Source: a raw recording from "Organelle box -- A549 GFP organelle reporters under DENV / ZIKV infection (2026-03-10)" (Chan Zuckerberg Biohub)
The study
Live A549 human lung adenocarcinoma cells, each well carrying one GFP-tagged organelle marker, were filmed on a spinning-disk confocal in uninfected, dengue-virus or Zika-virus wells. With this marker there are 8 dengue fields (well C1), 16 Zika fields (D1) and 32 uninfected fields (A1, B1).

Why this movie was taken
It is one dengue-well field (C1) from a collection made to follow organelle reporters over time with and without virus; it was not chosen for what it shows. Left: GFP-tagged NPM1, a nucleolus marker, as a maximum projection that may not span the cells' whole depth, shown with gamma 0.7 and fixed contrast, so the brightest parts can saturate. Right: label-free phase, one plane, reconstructed from brightfield. There are only 4 frames, at 0, 6, 12 and 18 h after the first; filming began a few hours after virus was added, dose not given. Scale 0.353 µm per pixel. No channel reports which cells are infected. Cells can move, divide or detach unseen between frames. Bleaching, drift and focus are uncorrected. Fields of one well may overlap and are not independent replicates.

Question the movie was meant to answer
In a dengue-exposed well, do the NPM1 signal, the nuclei or the cells' shape and number change over 18 h, and if so how, compared with uninfected wells?

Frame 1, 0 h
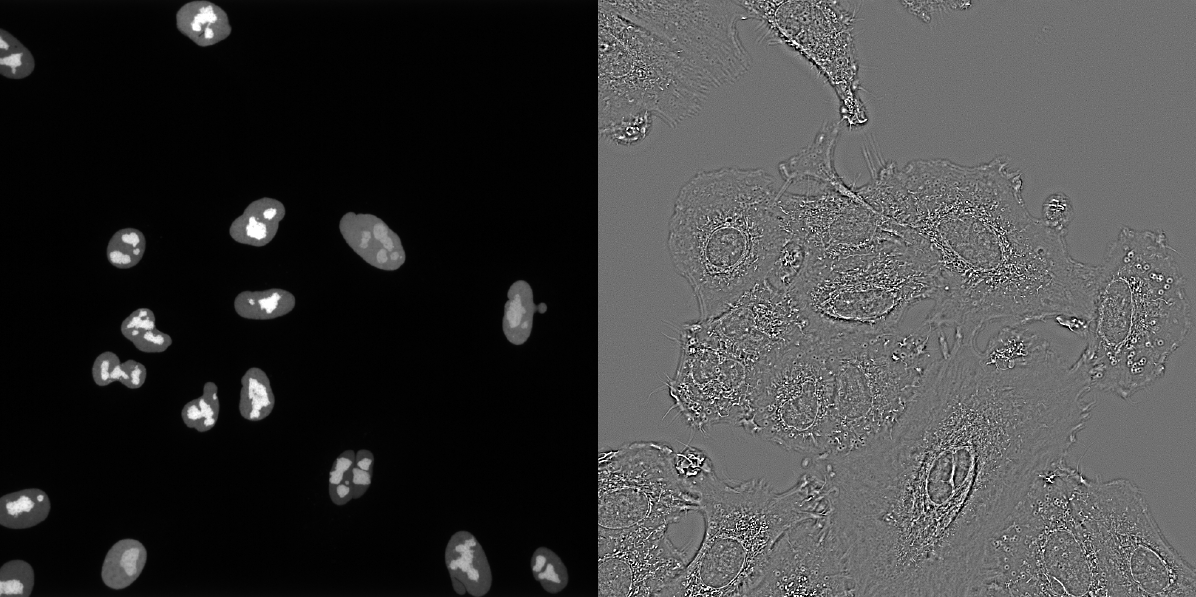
These A549 cells are in interphase with assembled nucleoli, the compartments where rRNA is transcribed, processed and packed into ribosomal subunits. NPM1 is concentrated in the outer granular layer, where it binds rRNA and ribosomal proteins and helps hold the nucleolus together as a liquid-like condensate (PMC4786410). It also exchanges with a dilute nucleoplasmic pool, seen here as the dimmer signal filling each nucleus. In other work, nucleolar stress moves NPM1 from nucleoli into the nucleoplasm (PMC5133708), and mitosis disperses it through the cell. No cell here is mitotic. In most nuclei the nucleoli are four to six times brighter than the nucleoplasm. Three nuclei with a brighter nucleoplasm reach only about twofold; uninfected wells also contain such nuclei, so they probably reflect reporter level or cell state rather than a viral effect.

Dengue virus replicates on ER membranes in the cytoplasm, but its capsid protein also accumulates in nucleoli of infected cells (PMC8709865). The experiment therefore asks whether infection disturbs this compartment or the cell around it.

About 18 nuclei carry one to several irregular, sharply bounded nucleoli. Several nuclei are lobed, one carries a small stalked bud, and one cell appears to hold two nuclei pressed side by side; such irregularity also occurs in the uninfected wells and does not identify infection. Most cells are flat and spread, with granular cytoplasm and thin lamellae, in loose islands with open space around them. A few small rounded bodies may be detached cells or debris. This is the starting state, some hours after virus addition.

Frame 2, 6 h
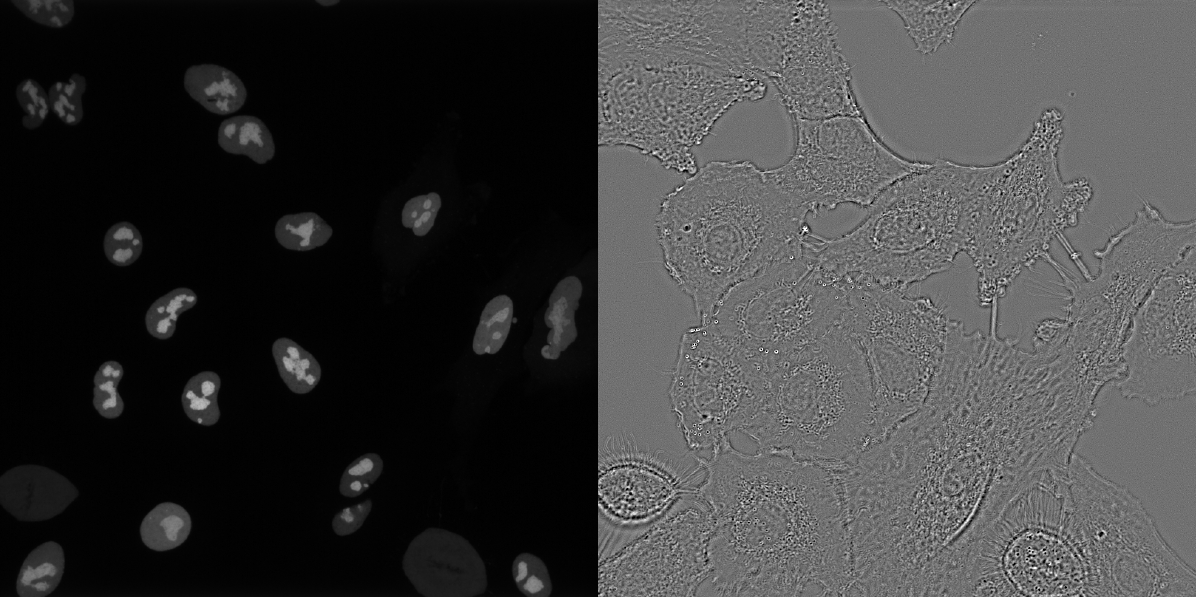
At least two cells have entered mitosis, so this dengue-exposed population is still cycling. Both have rounded up, held by radiating retraction fibres, and their nucleoli have disassembled: NPM1 now fills the whole cell dimly, except for a dark central bar, probably the metaphase chromosome plate. In other mammalian cells, mitotic entry halts rRNA synthesis and disassembles the nucleolus (PMC3347620), so this dispersal need not be a viral effect. Two neighbouring nuclei with many small nucleoli may be recent daughters rebuilding theirs, though no division was caught.

In at least two spread cells of the island margin NPM1 also fills the cytoplasm faintly, at roughly 5-8% of the nucleoplasmic level, and more weakly in a third, although their nucleoli are assembled. One has a nucleus less than half the area of the large nucleus that lay nearby at 0 h, which suggests a recent division with NPM1 still returning to the nucleus. Cytoplasmic NPM1 around intact nucleoli also occurs in uninfected wells, so it does not identify infection.

Other interphase cells keep well-defined nucleoli, which have changed shape as nuclei turned and moved. NPM1 has fallen by about 60% in nucleoli and nucleoplasm alike, so it has not been released from one to the other. Other fields of this well also dim now, one to near black and blurred, while uninfected wells do not; with softer phase detail here, poor focus explains the drop better than lost protein. The two side-by-side nuclei have moved apart within one spread cell. Cells remain spread, with no clear cell loss.

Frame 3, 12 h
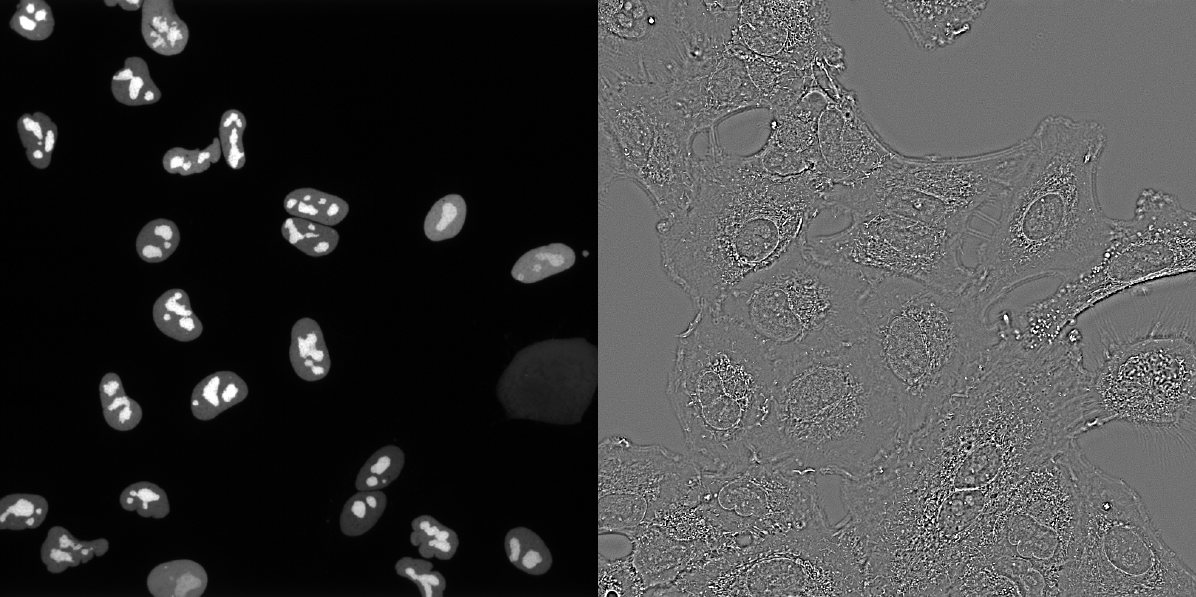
The population has kept dividing. The two cells that were in mitosis at 6 h are gone as rounded cells. A lobed pair of nuclei sits near where one rounded up, and new nuclei, one deeply lobed with a tail, lie around the other site, so both probably completed division and their daughters rebuilt nucleoli. A closely apposed pair has replaced a single central nucleus, probably another division. The field now holds about 25 interphase nuclei, although migration may add some. At the right edge another cell has rounded on retraction fibres with NPM1 dispersed. It lies where one of the cells with cytoplasmic NPM1 was at 6 h; if it is that cell, early interphase is an unlikely explanation for its earlier cytoplasmic signal. No interphase cell now shows clear cytoplasmic NPM1.

NPM1 is back near its 0 h level in nucleoli and nucleoplasm together, and the contrast between them is about fivefold, as at the start. The phase detail is sharp again too. The 6 h dimming was therefore temporary and probably a focus fault, not bleaching, loss of reporter or release from nucleoli. A few nuclei have weaker nucleolar contrast, but as many did at 0 h. The bud seen at 0 h now lies as a separate small body beside its nucleus, as a micronucleus would. Cells remain spread, with no obvious virus-induced damage or loss; infection status is unknown.

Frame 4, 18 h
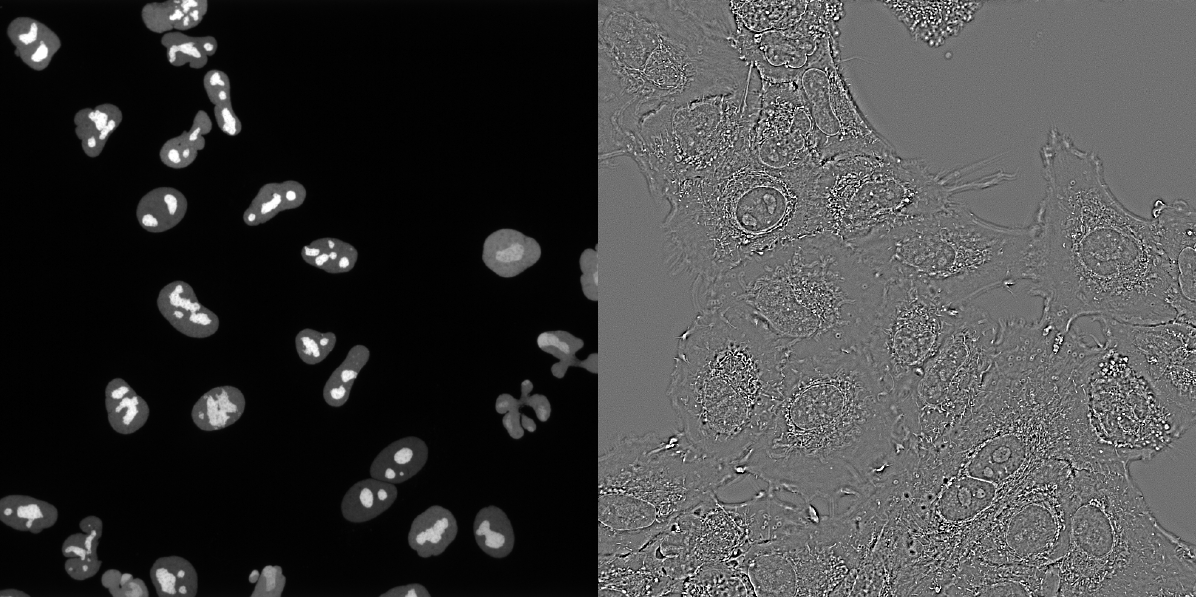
The mitotic cell at the right edge has left mitosis, probably abnormally. Where it stood there is now a deeply lobed, flower-shaped nucleus beside a second misshapen nucleus, apparently in a neighbouring cell, which favours a completed division. Faulty chromosome segregation with nuclear envelopes forming around scattered chromosome groups could explain the shapes. The cell with the flower-shaped nucleus is compact and strongly granular, so early degeneration remains possible. Its low nucleolar contrast, about twofold, is weak evidence of damage, because other cells along this margin have been similarly pale since 0 h. Uninfected wells also produce flower-shaped nuclei, so the shape does not show a virus effect.

Elsewhere division looks productive. Two smaller nuclei in neighbouring cells replace one central nucleus, and the apposed pair has probably separated as its daughters moved apart. Near the lower margin, a large pale nucleus has been replaced by two misshapen ones with matching NPM1 levels, probably its daughters. Some nuclei have enlarged, consistent with interphase growth or flattening. The field holds about 29 nuclei, with no clear mitosis.

Most nucleoli stay bright and sharply bounded; one nucleus now has a broader, mottled and less bright nucleolus. NPM1 shows no general release, and no widespread cell loss is visible. Because infected cells are unmarked, this cannot show whether dengue had an effect.

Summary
The nucleolus makes ribosomal subunits, and NPM1 helps form its liquid-like outer layer while exchanging with the nucleoplasm. At 0 h, about 18 interphase nuclei held bright nucleoli, and the cells lay in loose, spread islands. At 6 h, two cells had rounded into mitosis, dispersing NPM1 through the cell and leaving a dark bar, probably the chromosome plate; two or three spread cells also had faint cytoplasmic NPM1. By 12 h both mitotic cells had left mitosis, nearby nuclei had nucleoli, and another cell had rounded at the right edge. By 18 h two misshapen, weakly contrasted nuclei lay near that site.

The field then held about 29 nuclei, through division and probably some migration, and the islands had become more crowded. NPM1 fell by about 60% at 6 h in nucleoli and nucleoplasm alike and was back near its starting level at 12 h. Other fields of this well dimmed at 6 h too, one to a blurred near-blank, while three uninfected fields did not dim in this way, so poor focus is the likely cause. Nucleoli changed shape, but most stayed sharply bounded throughout.

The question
Partly. Within this field, nuclei rose from about 18 (0 h) to 20 plus two mitotic cells (6 h), 25 plus one (12 h) and 29 (18 h). Cells rounded for mitosis (6 and 12 h), but most stayed spread, without widespread rounding or detachment. Setting the 6 h dip aside, NPM1 intensity and its roughly fivefold nucleolar concentration hardly changed. Its location changed clearly only in mitosis and, briefly, in the cells with cytoplasmic NPM1.

Three uninfected fields looked much alike: nuclei also increased, nucleolar contrast also stayed near fivefold at 12 and 18 h, and mitosis, cytoplasmic NPM1, pale nuclei and a flower-shaped nucleus all occurred. So nothing seen here is clearly due to dengue. Nuclear shape is the one possible difference: at 18 h, 23 of 67 segmented nuclear bodies in three dengue fields were indented or lobed, against 11 of 59 in the uninfected ones, with no excess at 0 h (6 of 44 and 8 of 43) and little at 12 h. This is weak evidence: touching nuclei can count as lobed, fields of one well are not independent, and infected cells are unmarked, so an effect on a minority could be missed.

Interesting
1. Lobed nuclei near recent mitoses had different fates. One near a 6 h mitosis became smoother between 12 and 18 h, but one near the other mitosis and one in the upper island stayed lobed. Smoothing after division is therefore not general, and the flower-shaped nucleus could be an early stage or a lasting segregation error. Low confidence. Test: image chromatin and lamin every few minutes, in infected and uninfected cells, to see whether lobed nuclei accumulate with infection.

2. One central nucleus had compact nucleoli at 12 h but a mottled, less bright and slightly larger nucleolar region at 18 h. It could be approaching mitosis, when nucleoli start to disassemble, or under nucleolar stress. Low confidence. Test: a cell-cycle reporter, nascent rRNA labelling and dengue antigen staining.

3. The paired nuclei, probably in one binucleate cell, stayed together from 0 to 18 h. Their combined projected area nearly doubled, from about 230 to 435 µm², while nucleolar area hardly changed and the nucleoli became smoother and rounder. The nuclei may have flattened or turned as the cell spread, or grown; rounding could come from droplet fusion or slower rRNA synthesis. Moderate confidence in the change, low in its cause. Test: faster 3D imaging with rRNA labelling.

4. Cytoplasmic NPM1 at 6 h fits recent division in the cell with the small nucleus. The cell nearest the right edge, however, probably became the next mitosis, too soon for a fresh daughter. Late G2 or a leaky nuclear envelope could explain it instead. Low confidence. Test: track mitosis and a nuclear-import reporter together.

